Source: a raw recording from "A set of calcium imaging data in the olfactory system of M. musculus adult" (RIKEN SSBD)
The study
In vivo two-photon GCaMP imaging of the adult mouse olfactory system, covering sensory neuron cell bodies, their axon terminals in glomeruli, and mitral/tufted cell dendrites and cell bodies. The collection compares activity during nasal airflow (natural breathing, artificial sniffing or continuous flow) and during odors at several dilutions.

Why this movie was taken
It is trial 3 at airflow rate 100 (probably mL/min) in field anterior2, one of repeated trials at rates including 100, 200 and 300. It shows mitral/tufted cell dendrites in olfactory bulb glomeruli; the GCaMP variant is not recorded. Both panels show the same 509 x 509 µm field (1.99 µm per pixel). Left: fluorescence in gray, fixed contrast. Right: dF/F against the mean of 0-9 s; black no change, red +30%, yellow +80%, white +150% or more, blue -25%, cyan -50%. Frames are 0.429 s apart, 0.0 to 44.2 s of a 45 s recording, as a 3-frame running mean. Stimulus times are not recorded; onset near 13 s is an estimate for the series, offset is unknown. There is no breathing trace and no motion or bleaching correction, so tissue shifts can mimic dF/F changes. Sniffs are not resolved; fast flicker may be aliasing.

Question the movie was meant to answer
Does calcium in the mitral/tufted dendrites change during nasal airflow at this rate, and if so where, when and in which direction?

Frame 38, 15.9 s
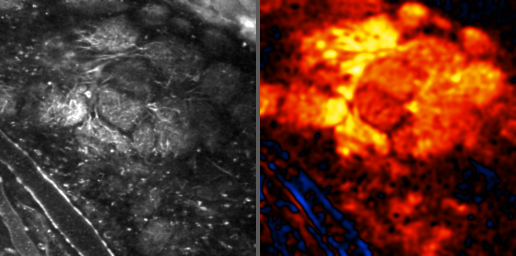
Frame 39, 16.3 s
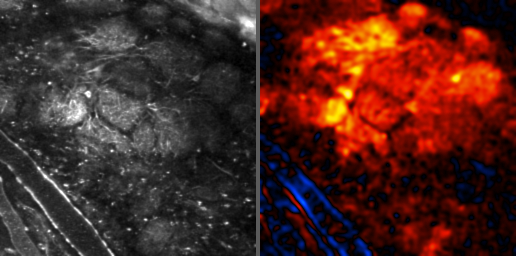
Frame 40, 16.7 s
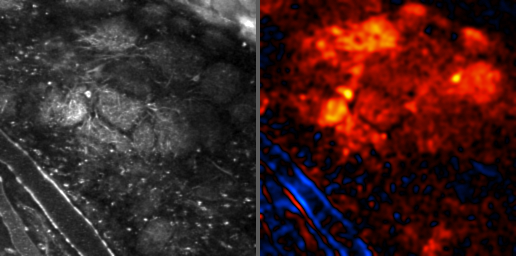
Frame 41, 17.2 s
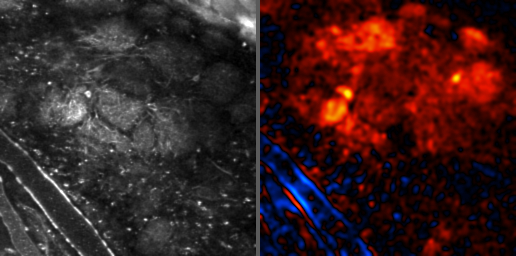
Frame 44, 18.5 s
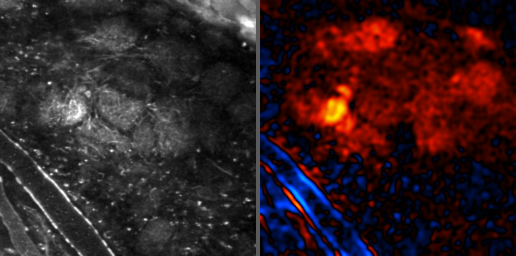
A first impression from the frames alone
Sites left out of the onset response rise seconds after the airflow probably ended, and one of them was first below rest. Seen: the patch beyond the lower far edge is slightly below its mean at 15.9-16.7 s, while neighbouring glomeruli are still strongly raised. What looks like the same patch is weakly raised at 28.8-35.2 s. The dim glomerulus near the vessel shows little onset response and rises over about the same late period, to about 12%. The notes treat the early dip and late rise of the far patch as separate events. Inference: these tufts may be inhibited by the broad response and then rebound, or be excited late by local circuits, giving an off-type glomerular response several seconds after flow ends. Slow recovery of blood volume or a focal shift is the main alternative, because the large vessel narrows over the same period.

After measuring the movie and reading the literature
Sparse bulb sites brighten after airflow response fades
In six of six recordings of one field of mouse olfactory bulb, the same two patches brighten by about 7-24% at 28.7-36 s, after most of the large airflow response has gone; one of them was first below rest in all six, but whether this is rebound from inhibition or a second weak stimulus is untested.

What is missing comes first. No movie varies flow duration, omits flow, or carries a breathing or valve trace, so flow offset and cause are untested.

What is seen is firm. Airflow excites most of this glomerular cluster at about 13 s. Later, two sites brighten in six of six movies: a dim patch beyond the cluster (+7.2 to +11.4% at 28.7-36 s) and a site near the large vessel (+10.9 to +24.2%), with regions drawn only from the other movies. Half-rise is at 27-30 s. Both exceed every shifted region in 6/6 once both sites are excluded from the null; an earlier null without that exclusion had failed for the far patch in 2/6. The far patch is also below rest first: -4.5 to -7.7% at 17-26 s, lower than every shifted region in 6/6, and 603 of 656 dip pixels lie inside the late area.

The description needs changes. The near site responds strongly at onset (+69 to +116%), so the two are not one left-out class. The central glomerulus is raised late in 5/6 but not in 100_4. The vessel dilates rather than narrows.

The rise is probably neural. It survives regression on vessel width in 6/6, is not in-plane motion, and in the far patch scales with local brightness. Against this, sharpness around the near site falls 2.5-6.1% late in 6/6, so a small focus change remains possible. The dip is less secure: it coincides with vessel dilation, and by 24-27 s undershoot is so widespread that the far patch stands out in only 1/6.

Does inhibition rebound? The far patch fits. Three measurements do not: an onset-weak glomerulus falls 5.4-9.3% below rest in 6/6 without rising later; the near site rises most, yet is still above rest at 17-26 s at rates 200 and 300; and deeper far dips do not give higher rises (r = +0.56, n=6). Residual odor or altered breathing exciting a few glomeruli would explain shared timing, but it has no direct evidence and does not explain the dip.

The nearest opened paper shows OFF and rebound responses of juxtaglomerular neurons to odor (PMC3578271). New here, if the cause were shown, would be M/T dendrites and airflow. The probable source, Iwata et al. 2017, could not be read and may plot these traces. All data are from one field. This is a reproducible effect of a familiar kind; its cause cannot be told.

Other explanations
1. Inhibition then rebound / off-type response, about 35%. FOR: far dip at 17-26 s is below every shifted ROI in 6/6 and shares pixels with the rise. AGAINST: near site is +2.6% and +7.7% at 17-26 s in 200_1 and 300_3, and in the four rate-100 movies below every shift in only 1 (100_2), yet rises most; it does fall to -2.3 to -8.0% at 24-27 s, but below every shift in only 2/6. An onset-weak glomerulus in the cluster is 5.4-9.3% below rest at 24-27 s in 6/6 with late -0.9 to +1.9%. Deeper far dips do not give higher rises (r = +0.56, wrong sign, n=6). Near the end of the dip, 24-27 s, undershoot is widespread: control disc -1.6 to -3.2% in 6/6.
2. Blood absorption: about 10% for the rise, about 40% for the dip. FOR: the dip coincides with dilation; vessel-regression slope is negative at both sites in 6/6; rise and vessel width anticorrelate over 24-44 s (-0.37 to -0.75). AGAINST: rise survives regression; vessel near baseline while the rise comes and goes; shifted tissue does not dip as far at 17-26 s, though weak activity there could mask it.
3. Focus shift, about 5%. FOR: the near-site sharpness loss above, and in the main movie a neighbouring region's sharpness -11.2% at 17-24 s and -4.5% late. AGAINST: rises confined to the same sites in 6/6.
4. Clock-time event unrelated to flow, about 5%: not testable.

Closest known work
Nearest opened: PMC3578271 (passages): juxtaglomerular neurons with OFF responses to odor offset, shown by varying duration, and inhibited neurons with rebound spiking in 4/7. Same: off/rebound in the glomerular layer. Differs: juxtaglomerular cells, odor, verified offset. Left as new, if the cause were shown: M/T dendritic patches, airflow without added odor, a rise lasting about 10 s.
PMC6397952 (passages): subset of M/T cells respond to odor decrements, likened to OFF; units, per sniff.
PMC8127944 (passages): widefield M/T glomeruli; includes 1 s after plume because inhibition can cause rebound in tufted cells; no seconds-long late rise in passages seen.
PMC3610170 (passages): apparent offset responses in M/T imaging with sniff bursts; closest support for the breathing reading.
PMC13116878 (passages): airflow drives about 50% of OSN glomeruli and M/T dendrites of 80%, as it cites Iwata 2017; no late phase in passages seen.
PMC12506969 (passages): airflow discrimination and inhibition; no M/T off patch seen.
PMC11908152 (passages): M/T glomerular suppression grows with excitation elsewhere; bears on the dip.
PMC6597857 (passages): clean-air inhalation can suppress M/T cells; inhalation time scale.
PMC5719977, PMC7335155, PMC3027679 (passages searched): nothing matching. PMC6596515 (airflow patterns): not open, not read.

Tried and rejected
Could the processing have made it? 3-frame averaging cannot create a rise lasting about 10 s; gamma was inverted; the 0-9 s baseline is not the cause (2.1-12.0 s gives the same); bleaching would lower, not raise, selected sites; no clipping in the near ROI. The far patch is dim (about 20/255 linearised), with dip and rise of only 1-2 gray levels averaged over 725-825 pixels; detector offset is not subtracted, so percentages are approximate. Window and boxes were picked on the main movie, but five other movies repeat it.
Rejected: in-plane motion; vessel narrowing; vessel width as sole cause of the rise; uniform 'left out at onset' class; early depth predicting late height (n=6). First null failed for far in 2/6 because nothing kept shifts off the near site; 6/6 when both sites were excluded. 'Steepest fall' as flow offset was inconsistent (19.3-24.0 s) and not used. Outside the far patch, dip and late maps correlate weakly, r -0.35, but no disc there dipped below -2% over 17-27 s, so that gives little test of rebound.

